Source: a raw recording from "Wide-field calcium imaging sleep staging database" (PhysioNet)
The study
The collection holds GCaMP recordings of 12 mice at 16.81 Hz, in 10 s epochs that the authors scored as wake, NREM sleep, REM sleep or artefact.

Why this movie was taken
It is one minute of one recording of mouse Ms1, chosen to include a change of state if there was one, not for what it shows; it may be uneventful. The authors scored all six 10 s epochs awake. No stimulus or treatment is mentioned. It is live widefield imaging of the calcium sensor GCaMP over the whole dorsal cortex, as processed by the authors; single cells are not resolved. Single panel, front of the brain apparently up, black outside the brain. Mid-grey is baseline, white +1.2%, black -1.2%, with one contrast for the whole movie, set separately for each movie. The whole-brain mean appears to have been removed, so shared slow waves are hidden and regions can look opposed. 504 frames cover 0 to 60 s (about 0.12 s apart), each the mean of 2 and enlarged 4-fold. Scale and the exact mouse line are not given.

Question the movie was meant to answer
How does the calcium signal vary across the dorsal cortex and over time during this minute, and does its pattern change between the scored epochs?

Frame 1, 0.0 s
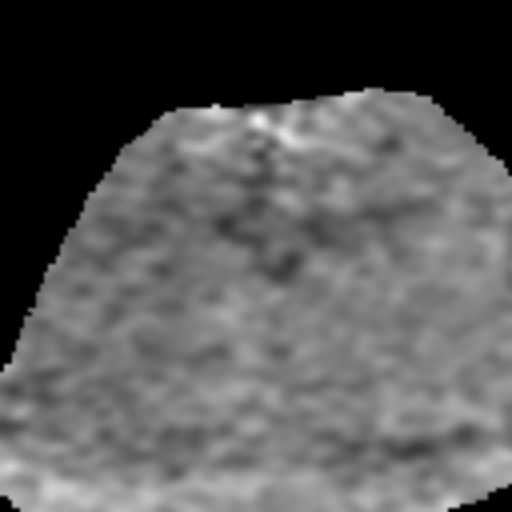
The mouse's dorsal cortex is awake by the authors' scoring, and its activity here is weak and patchy, with no region dominating. The sheet runs from frontal and motor areas at the front, through somatosensory cortex, to retrosplenial cortex at the midline and visual cortex at the back. When neurons fire, calcium enters through voltage-gated channels and synaptic receptors and GCaMP brightens, so each point pools many cell bodies, dendrites and axons, probably weighted to the upper layers. Thalamic input, callosal and other long-range connections usually make matching areas of the two hemispheres rise and fall together. In other work, acetylcholine and noradrenaline in wakefulness break up the large slow waves of NREM sleep into smaller, regional patterns tied to movement and sensation. This minute asks how such patterns shift during scored wakefulness.

Now most of the cortex sits near baseline in fine mottling. Signal is above the brain-wide mean at the frontal midline and along the back margin, and below it in medial frontal patches and a strip near the back of one hemisphere. The narrow shapes near the midline and edges could partly reflect blood vessels or residual blood absorption. With the mean removed, a dark patch means less than average, not necessarily silenced neurons.

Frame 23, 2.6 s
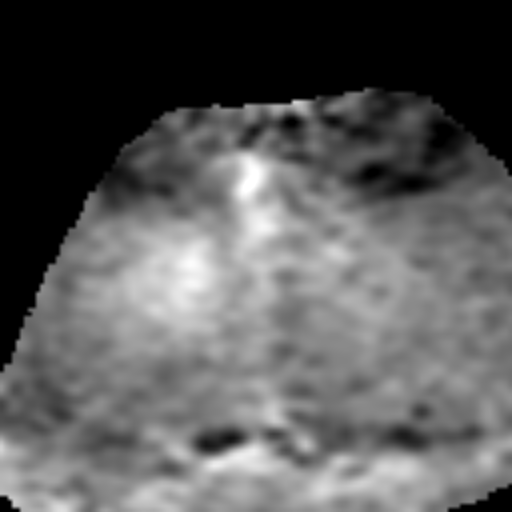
The awake cortex goes from weak mottling to a strong regional pattern within about a quarter of a second. From about 1.3 to 2.4 s, frontal motor cortex of one hemisphere stands up to 0.4% above the mean. Between 2.4 and 2.6 s a broad patch of the opposite hemisphere, probably limb sensorimotor cortex, rises to about 0.7%, the medial frontal midline brightens, and both frontal poles fall below the mean, reversing the earlier frontal rise.

So abrupt and one-sided a patch would fit neurons recruited together around a limb movement, with motor output and returning touch and proprioceptive input driving calcium entry; behaviour is not shown, so this is a guess. Its counterpart across the midline is less than half as strong, which suggests that callosal coupling does not enforce symmetry here. The frontal lows may be relative, since subtracting a raised mean darkens less active areas.

Sharp light-dark pairs along the back margin appear at the same instant and suggest that the brain moved. The narrow midline brightening belongs with them, and the frontal midline also flips sign earlier, so both are weak evidence of neuronal activity.

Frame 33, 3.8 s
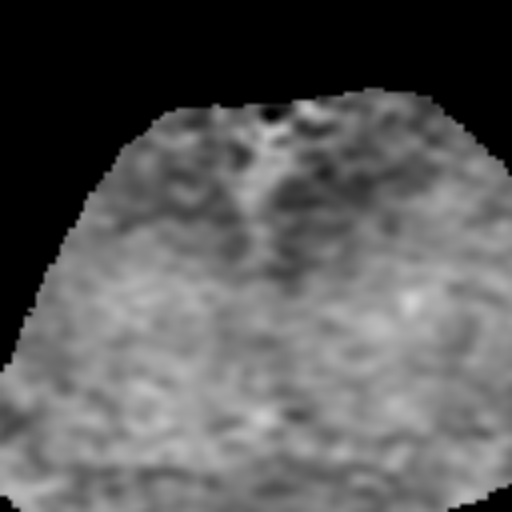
The sensorimotor burst dies away and the awake cortex settles into a more symmetric front-to-back difference. The one-sided patch fades between 2.6 and 3.0 s, leaving both hemispheres' central cortex similarly, slightly above the mean. Fewer spikes would let pumps and exchangers clear calcium and GCaMP release it; because the sensor lags, firing probably fell before the brightness did.

Lateral frontal cortex stays low on both sides, deepest around 2.9 to 3.0 s, then recovers partway by 3.5 s. The low therefore outlasts the patch, so that patch alone cannot explain it. Matched timing across the midline suggests shared callosal or thalamic drive, but frontal cortex could have quietened or the rest risen. By 3.8 s a weaker low reaches medial frontal motor cortex.

The narrow midline strip fades, brightens again at 3.6 s and weakens within a fraction of a second, which supports a vessel or movement contribution. The back-margin pairs have also largely gone.

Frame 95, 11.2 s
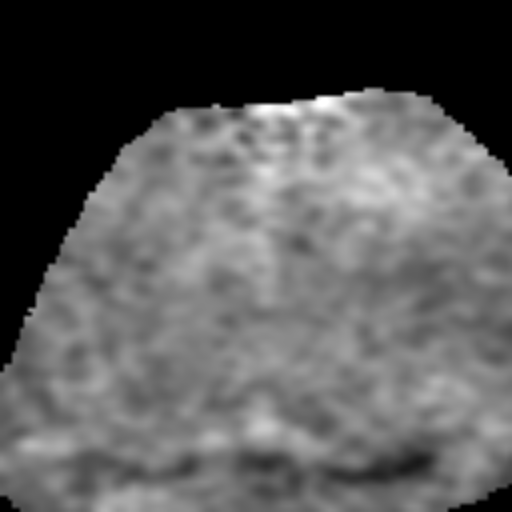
The awake cortex passes twice through a front-low, centre-high pattern, then reverses. At 4.5 to 5.0 s the low spans medial and lateral frontal motor cortex in both hemispheres. The central rise has moved across the midline: it reaches about 0.4% in the hemisphere opposite the first burst while the first side returns to baseline. Sensorimotor neurons of the second side may now be recruited, perhaps by movement of the other limbs. By 6.3 s the pattern is nearly gone.

Both central areas rise again from 8.3 s, and from 8.9 to 9.8 s frontal cortex falls about 0.5% below the mean on both sides. This return without a one-sided patch supports a shared bilateral influence, perhaps thalamic, callosal or arousal-related, but less frontal firing and more firing elsewhere remain indistinguishable. Central cortex then drops below the mean by 9.8 s as frontal cortex recovers. The reversal falls close to the 10 s boundary, yet both epochs are scored awake, so a shift within wakefulness, such as movement giving way to stillness, is likelier than sleep. By 11.2 s one frontal motor area is modestly above the mean.

The frontal midline is very bright at 5.0 and 10.0 s but dark at 8.8 s, and a narrow dark band follows the back margin at 11.2 s; vessels or movement probably contribute to both.

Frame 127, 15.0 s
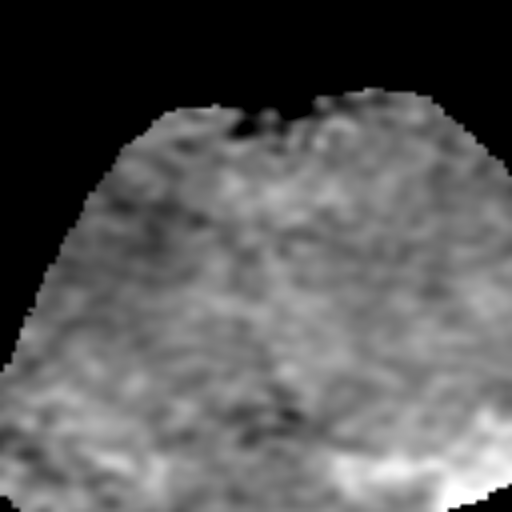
The awake cortex holds a frontal activation for about three seconds, then loses most of it, while central sensorimotor cortex stays a little below the brain-wide mean. Frontal motor cortex of one hemisphere stays raised from 11.2 to 14.4 s, dipping near 12.5 s, reaching the midline at 14.4 s when it is strongest at about 0.45%, and is weak by 15.0 s. Such persistence fits sustained or repeated firing, perhaps kept up by recurrent cortical and thalamic loops, better than one brief volley whose calcium would clear sooner.

Sensorimotor cortex of the other hemisphere is low from 12.5 s, and a milder low is clear in its partner at 13.7 s, so the drop in firing, if it is one, is already bilateral. Lateral frontal cortex opposite the activation dips at 12.5 s, recovers by 13.7 s and is low again at 15.0 s, after the frontal rise fades. Mean subtraction could contribute while the frontal rise lasts, but not to this last low.

The back-lateral corner on the frontally active side brightens by 11.8 s, dims around 13.7 s and is strongest at 15.0 s. Visual cortex may contribute, but its edge-hugging shape, with the frontal midline edge turning dark as it peaks, makes movement or blood-volume change at least as likely.

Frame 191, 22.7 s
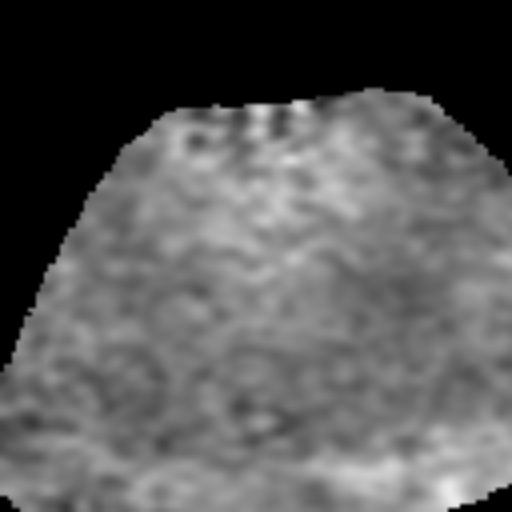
The awake cortex settles into the reverse of its early front-to-back pattern: sensorimotor cortex lies below the mean on both sides while medial frontal cortex stands above it. The first hemisphere's low nearly lifts at 17.0 s and returns by 18.0 s, at its clearest around 18.8 s with a weaker partner. The two are equal, about 0.2% below the mean, at 22.2 s and only slightly shallower by 22.7 s. The paired positions suggest shared callosal or thalamic influence, at first with a side bias. A course of many seconds makes a real drop in sensorimotor firing plausible, perhaps during reduced movement or touch, but mean subtraction cannot exclude the alternative.

Medial frontal cortex is raised from 16.3 to 20 s, ebbs, and is raised again at 22.7 s. The frontal motor area active earlier rises with it to about 0.4% at 18.0 to 19.5 s, so its neurons may be recruited again, and part of the sensorimotor low could then be contrast.

The back-lateral corner halves by 19.5 s and rebrightens by 21 s, too unsteady for slow blood volume alone. The pattern does not switch at the 20 s epoch boundary, in keeping with continued wakefulness.

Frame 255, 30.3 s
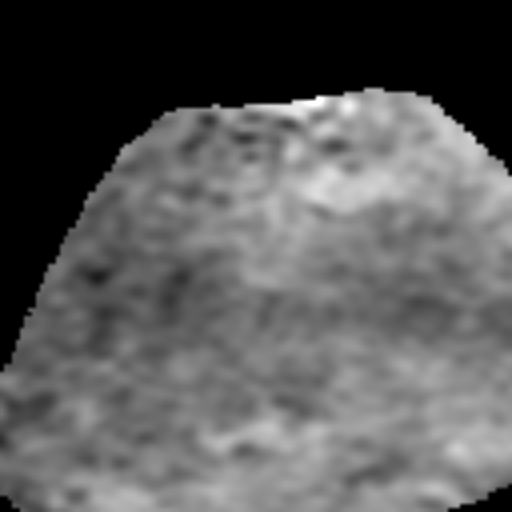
Sensorimotor cortex stays mostly below the brain-wide mean, lifts on both sides after a brief jolt at 27.9 s, then falls again. The paired lows of 24.0 s are shallower by 25.2 s. At 27.9 s the medial frontal midline flashes to about 0.8%, a dark line runs along the back margin and one lateral edge darkens, nearly all within a quarter of a second. Such sharp, simultaneous edges probably mark a movement of the mouse. Both sensorimotor lows then stay near baseline until about 29.0 s, as if touch and proprioceptive input briefly raised firing there, though one case is weak evidence. By 30.3 s the low is back, mainly in one hemisphere.

Posterior lateral cortex of one hemisphere rises broadly from about 25.5 s, peaks near 28.1 s and is still raised at 30.3 s, with a brief, weaker partner around 27.8 s. Visual and neighbouring association neurons may be recruited, and five seconds of signal outlasts the jolt. Lateral frontal cortex also dips on both sides at 25.2 to 25.6 s and rises briefly, mainly on one side, at 26.5 s.

By 30.3 s frontal motor cortex on the previously active side rises again. This follows the 30 s boundary but resembles earlier scored wakefulness, so it does not suggest a state change. The darkening and rebrightening front edge remains suspect.

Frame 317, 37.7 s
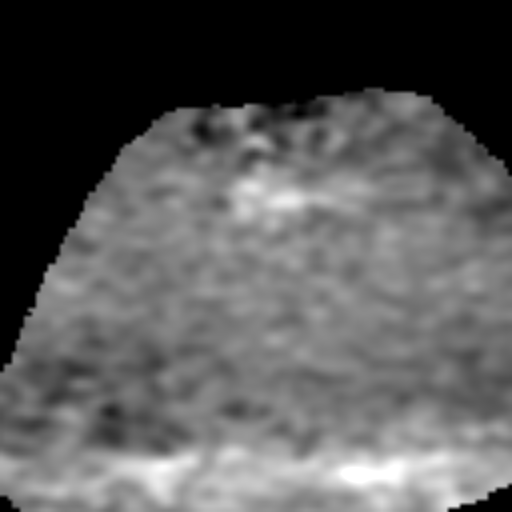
The awake cortex now holds a more pronounced, longer-lasting arrangement: medial frontal cortex stays above the brain-wide mean while central and lateral sensorimotor cortex lies below it. The one-sided frontal rise at 30.3 s has spread to the midline by 32.2 s, sags at 33.4 s, and holds at 0.5 to 0.6% at the midline from 34.0 to 36.6 s, before shrinking to a small midline focus by 37.7 s. This suggests continued firing, perhaps in secondary motor and cingulate neurons linked through the callosum and thalamus. On one side, however, the rise is a straight, transverse strip with a sharp rear edge, which suggests that a surface vessel, a skull suture or slight movement adds to it.

Paired sensorimotor lows are clearest at 34.0 s and shallow by 37.2 s, while posterior lateral cortex of one hemisphere stays about 0.3% below the mean. The pale midline strip between the lows hardly brightens itself; it stands out because its flanks darken. It is therefore little evidence that retrosplenial neurons fire more as sensorimotor neurons fire less, and mean subtraction exaggerates any opposition.

The bright back band persists from 31.5 s. Its straight front edge crosses the midline without following visual areas, so sinus blood, tissue behind the cortex or movement is likelier than visual firing alone.

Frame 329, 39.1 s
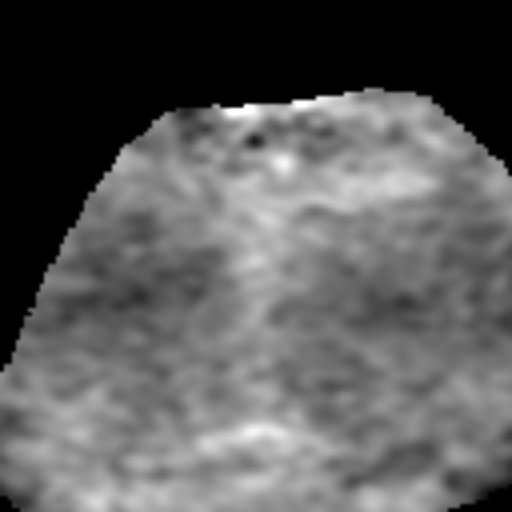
The paired sensorimotor lows deepen again within about a second, so the awake cortex re-enters its medial-high, lateral-low arrangement instead of leaving it. In one hemisphere the low lies toward the back at 37.7 s, and lies in central sensorimotor cortex by 38.6 s. The partner's low is diffuse at first and clearest at 39.1 s. This apparent forward shift could be a travelling drop in firing, but sensorimotor neurons quietening while posterior ones recover would look the same.

The midline strip brightens from 38.4 s as the lows deepen, this time in its own signal and not only by contrast, which fits opposition between medial and sensorimotor networks, though the sinus and mean subtraction remain alternatives. Frontal motor cortex also rises again, more on one side by 38.9 s, after the sensorimotor lows have begun to deepen; local firing may be renewed, but the rise lies in the same sharp-edged strip as before.

The straight back band fades between 38.2 and 39.1 s as the frontal strip brightens, breaking into weaker patches and leaving a midline arc. Retrosplenial neurons may contribute to the arc. The two ends of the brain trading brightness within a second suggests slight movement or mean subtraction more than slow blood volume.

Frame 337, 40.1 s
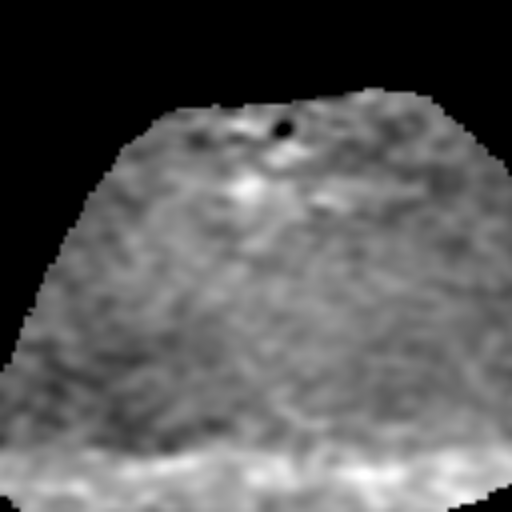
The awake cortex leaves its medial-high, lateral-low arrangement within about a second. Both central sensorimotor lows weaken by 39.5 s and are nearly gone by 40.0 s, probably as firing recovers there, while a low develops in posterior lateral cortex of one hemisphere by 39.5 s and persists to 40.1 s. Its weak partner suggests that shared callosal or thalamic drive no longer dominates; local quietening of visual or neighbouring association neurons is possible.

Frontal motor cortex starts brighter on one side, narrows toward the midline by 39.6 s, then mostly fades to small foci, as if its firing subsides. It fades after the sensorimotor lows have begun to lift, so contrast with a bright frontal cortex is not the only cause of those lows. The midline strip fades with them, again fitting network opposition.

The straight back band returns steadily between 39.1 and 40.1 s as the frontal signal falls. That exchange of brightness between the two ends could come from slight movement or mean subtraction, which may also contribute to the low's apparent backward travel. These changes begin before 40 s and suggest no new state.

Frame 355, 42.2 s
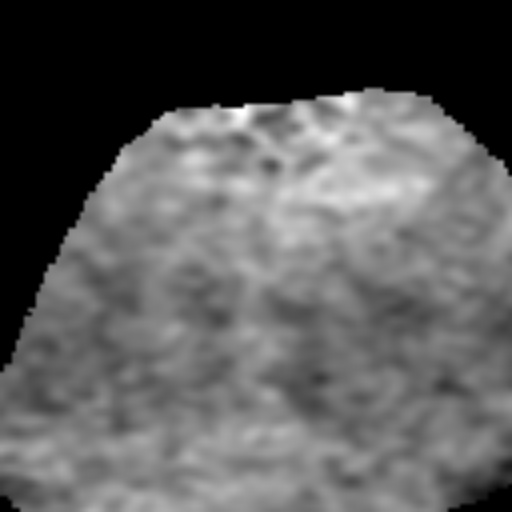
The awake cortex re-enters its medial-high, lateral-low arrangement, then shifts toward frontal activation. The posterior lateral low in one hemisphere persists and extends into central sensorimotor cortex by 41.2 s, gaining a clear partner by 41.5 s, when the pair is deepest; it is patchy by 42.2 s. Because the posterior low does not lift as the central one deepens, firing probably drops over a wider area, which weakens my suggestion of a low travelling forward.

Frontal motor cortex opposite the posterior low falls below the mean at 40.4 to 40.8 s, then rises from 41.5 s and is strongest at 42.2 s, when the sensorimotor lows are weakening. Renewed firing there is therefore likelier than simple contrast with those lows. However, the rise again lies largely in the sharp-edged strip, and the straight back band fades as it brightens, so movement or vessels probably contribute. The midline strip stands out between the lows mainly because its flanks darken; its own signal hardly changes, so it adds little evidence for network opposition. This recurrence after 40 s fits continued wakefulness.

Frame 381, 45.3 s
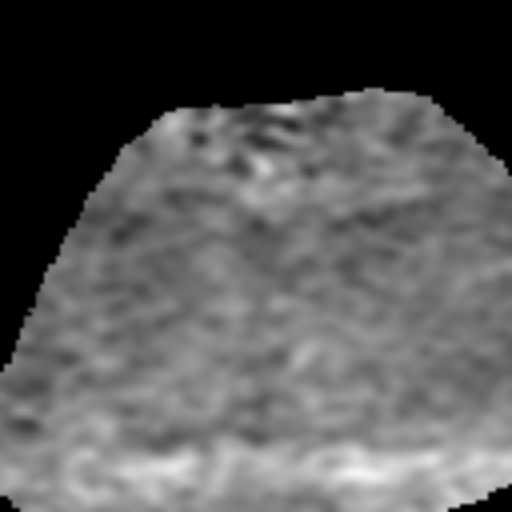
The awake cortex brightens frontally in two pulses about two seconds apart, with a brief medial-high, lateral-low state between them. Activation in one frontal motor area extends to the midline by 42.7 s and ebbs by 43.3 s. Medial frontal cortex then brightens at 43.8 s as paired sensorimotor lows deepen. By 44.3 to 44.9 s the signal again extends into the originally active frontal motor area, the side bias of earlier rises, while the lows fade. A local motor circuit repeatedly re-engaged by thalamic or callosal input could produce this, perhaps around movement.

The bias itself is doubtful as neuronal evidence, because the one-sided part is again the straight-edged strip. The back band is weakest at each frontal pulse and strongest at 43.3 and 45.3 s, when the frontal signal is low. Two brain ends that trade brightness with almost no delay fit slight tilting of the head or mean subtraction at least as well as opposed firing. Most of the frontal signal vanishes between 44.9 and 45.3 s; calcium clearance could be that quick, but the band's simultaneous return means that part of the drop may not be neuronal. No new state is evident.

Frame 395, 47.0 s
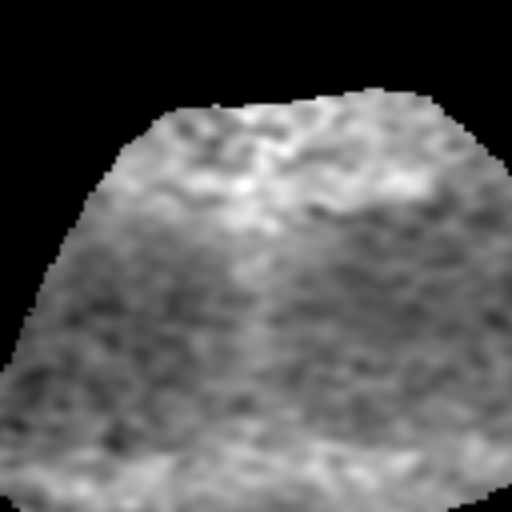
The awake cortex deepens its medial-high, lateral-low arrangement, this time building it into a strong bilateral frontal activation. Sensorimotor cortex of one hemisphere, only slightly low at 45.3 s, drops further by 45.9 s, and its weaker partner is evident by 46.4 s. Frontal motor cortex opposite the first low then rises, the whole frontal region joins by 46.8 s, and it is brightest at 47.0 s. The low leads by about half a second or more, as it did near 41 s, so contrast with the frontal rise cannot explain its start. Sensorimotor firing may drop before frontal neurons are recruited, perhaps through callosal and thalamic loops. Mean subtraction may deepen it later.

By 47.0 s the first low reaches posterior lateral cortex after central cortex, the opposite of the order at 41 s, so there is no fixed back-to-front route. Smooth, bilateral frontal brightening is better evidence of firing than the earlier one-sided rises, but it still has a sharp rear edge on one side and the back band fades from 45.9 s as it grows, so movement or vessels may contribute. The midline strip stands out chiefly by contrast with the darker flanks. Nothing suggests a new state.

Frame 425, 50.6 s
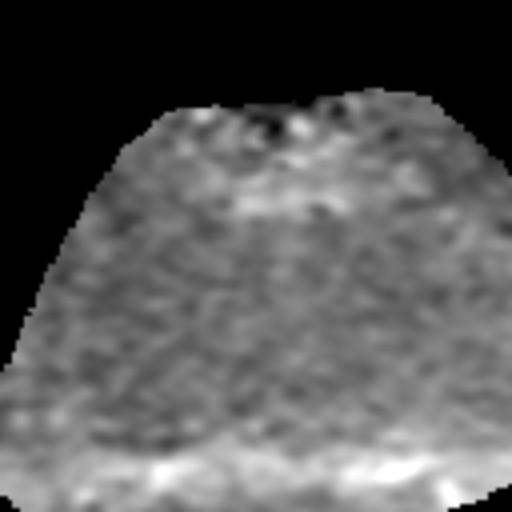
The awake cortex winds down its bilateral frontal activation over about three seconds, first at the sides and last at the midline. The whole frontal region stays raised at 47.6 s. By 48.2 s lateral frontal cortex has faded in the hemisphere of the first sensorimotor low, and it falls below the mean by 49.5 s, leaving medial cortex and the usually active frontal motor area, which shrink to a medial focus by 50.0 to 50.6 s. This slow retreat, unlike the rapid loss at 45.3 s, suggests that firing tapers instead of stopping at once, with secondary motor and cingulate neurons perhaps sustained longest by thalamic loops.

The first hemisphere's sensorimotor low does not recover with it: it stays about 0.3% below the mean to 50.6 s, while its partner becomes shallower by 50.0 s. Because the low outlasts most of the frontal signal, contrast with frontal cortex cannot be its main cause, and a lasting reduction of sensorimotor firing, perhaps while the mouse is still, is plausible.

The back band stays bright alongside the strong frontal signal at 48.2 s, so the two are not simply opposed. Its straight edge and the dark spots at the frontal midline still suggest vessels or movement. The decline begins before 50 s and marks no new state.

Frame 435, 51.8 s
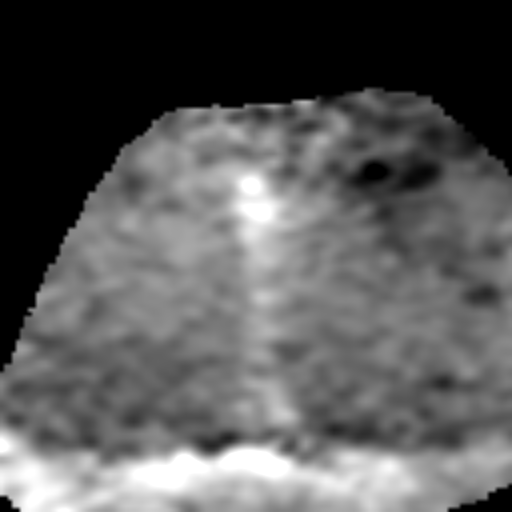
The awake cortex comes out of its medial-high, lateral-low arrangement, and an abrupt change that is probably not mainly neuronal follows. At 50.8 s sensorimotor cortex in the hemisphere that usually leads is still well below the brain-wide mean, with a weaker partner, while medial frontal cortex stays raised. From 51.0 s this low starts to lift, and by 51.5 s it remains only in posterior cortex, as frontal motor cortex of the same hemisphere rises, against the usual side bias. Sensorimotor firing may be recovering as frontal neurons are recruited, perhaps at the start of a movement, since the lift begins about half a second before any sharp edge appears.

From 51.5 to 51.8 s the midline strip turns sharply bright, most intensely at its frontal end, compact dark spots appear in the opposite frontal cortex, exactly where the bright strip lay, and the back band intensifies behind a dark rim. Such simultaneous, narrow changes suggest that the brain shifted or that sinus blood changed. That one fixed place can turn from bright to dark so fast supports a vessel, suture or movement share in the earlier one-sided frontal rises. Nothing requires a change from wakefulness.

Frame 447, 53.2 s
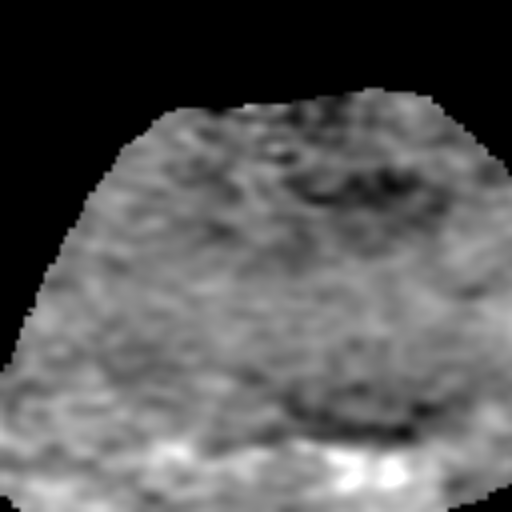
The awake brain goes through a second, stronger pulse that probably reflects movement more than neuronal firing. The midline strip collapses within about a quarter second of 51.8 s, and the frontal dark spots weaken by 52.0 s. From 52.5 to 53.0 s they form one dense patch, with a dark arc against the back band and a thin oblique line across the opposite frontal cortex. Between 53.0 and 53.2 s the patch and band weaken, and one back corner switches from about 0.9% above the mean to 0.5% below it. So large a step in two frames, without recovery by 53.2 s, is too abrupt for blood volume and fits the brain settling in a new position as the mouse moved.

Beneath this, central cortex of both hemispheres rises above the mean from 52.4 to 53.0 s, as if sensorimotor neurons were receiving movement-related input. The change continues the lift that began before the sharp edges, although subtracting a mean lowered by the dark patches could add to it. The medial frontal signal fades below the mean by 52.5 s, so its firing may be subsiding. Nothing suggests leaving wakefulness.

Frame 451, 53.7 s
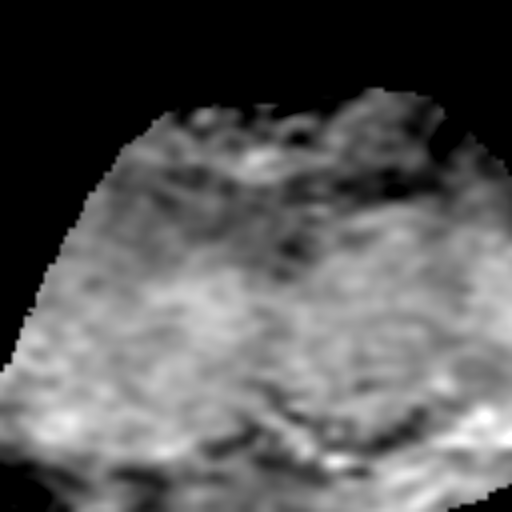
The awake brain probably enters a larger movement while central sensorimotor cortex becomes more active in both hemispheres. From 53.3 s dark edges return at both ends of the brain: an oblique band across one frontal cortex with a notch at its outer margin, and a broken line along the back margin. The back corner that switched at 53.2 s stays dark. The edges peak around 53.4 to 53.6 s, so the weakening at 53.2 s was only a lull. Simultaneous adjoining bright and dark edges fit vessels or tissue shifting better than firing.

Central cortex, about 0.2% above the mean at 53.4 s, is broadly brighter on both sides by 53.6 to 53.7 s, as the back-margin line weakens, and posterior lateral cortex brightens too, more in one hemisphere. Returning touch and proprioceptive input could recruit these neurons during movement, but the remaining dark areas may still lift them through mean subtraction. A smoother low now spans medial frontal cortex and one frontal motor area, reviving the early front-low, centre-high pattern; firing may be subsiding there. This resembles aroused wakefulness, not sleep onset.

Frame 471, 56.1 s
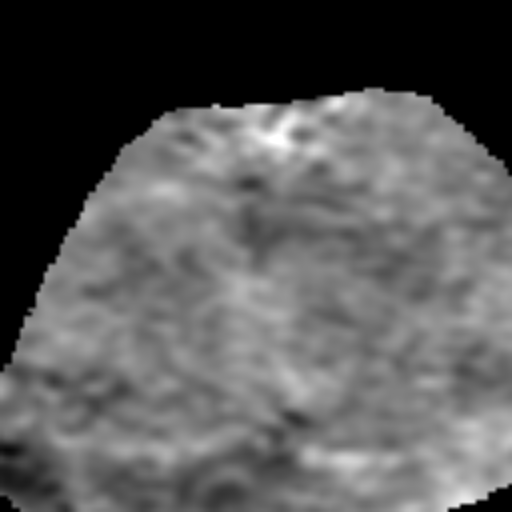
The awake cortex holds its front-low, centre-high pattern for about a second and a half, then relaxes toward baseline. The dark frontal band, probably from movement, weakens by 54.0 s, partly returns at 54.5 s and is fainter by 54.9 s. Central cortex nevertheless stays raised on both sides until 54.9 s, and in one hemisphere until 55.2 s, so contrast with that band cannot be its only cause; sustained touch and proprioceptive input during movement could keep sensorimotor neurons firing. One back corner stays dark throughout, as if the brain were still held in its new position.

The smoother bilateral low in medial frontal and frontal motor cortex also outlasts the sharp edges, making reduced firing there more plausible, although mean subtraction still links it to the central rise. By 55.7 s the rise has narrowed to the midline as lateral cortex of one hemisphere darkens. By 56.1 s lateral frontal cortex has turned upward, strongly in that hemisphere, leaving a faint midline strip between weak, patchy lateral areas, so frontal neurons may be recruited as sensorimotor input falls.

The frontal midline stays bright and changes shape while neighbouring frontal cortex is low, again suggesting vessels or movement. Nothing suggests leaving wakefulness.

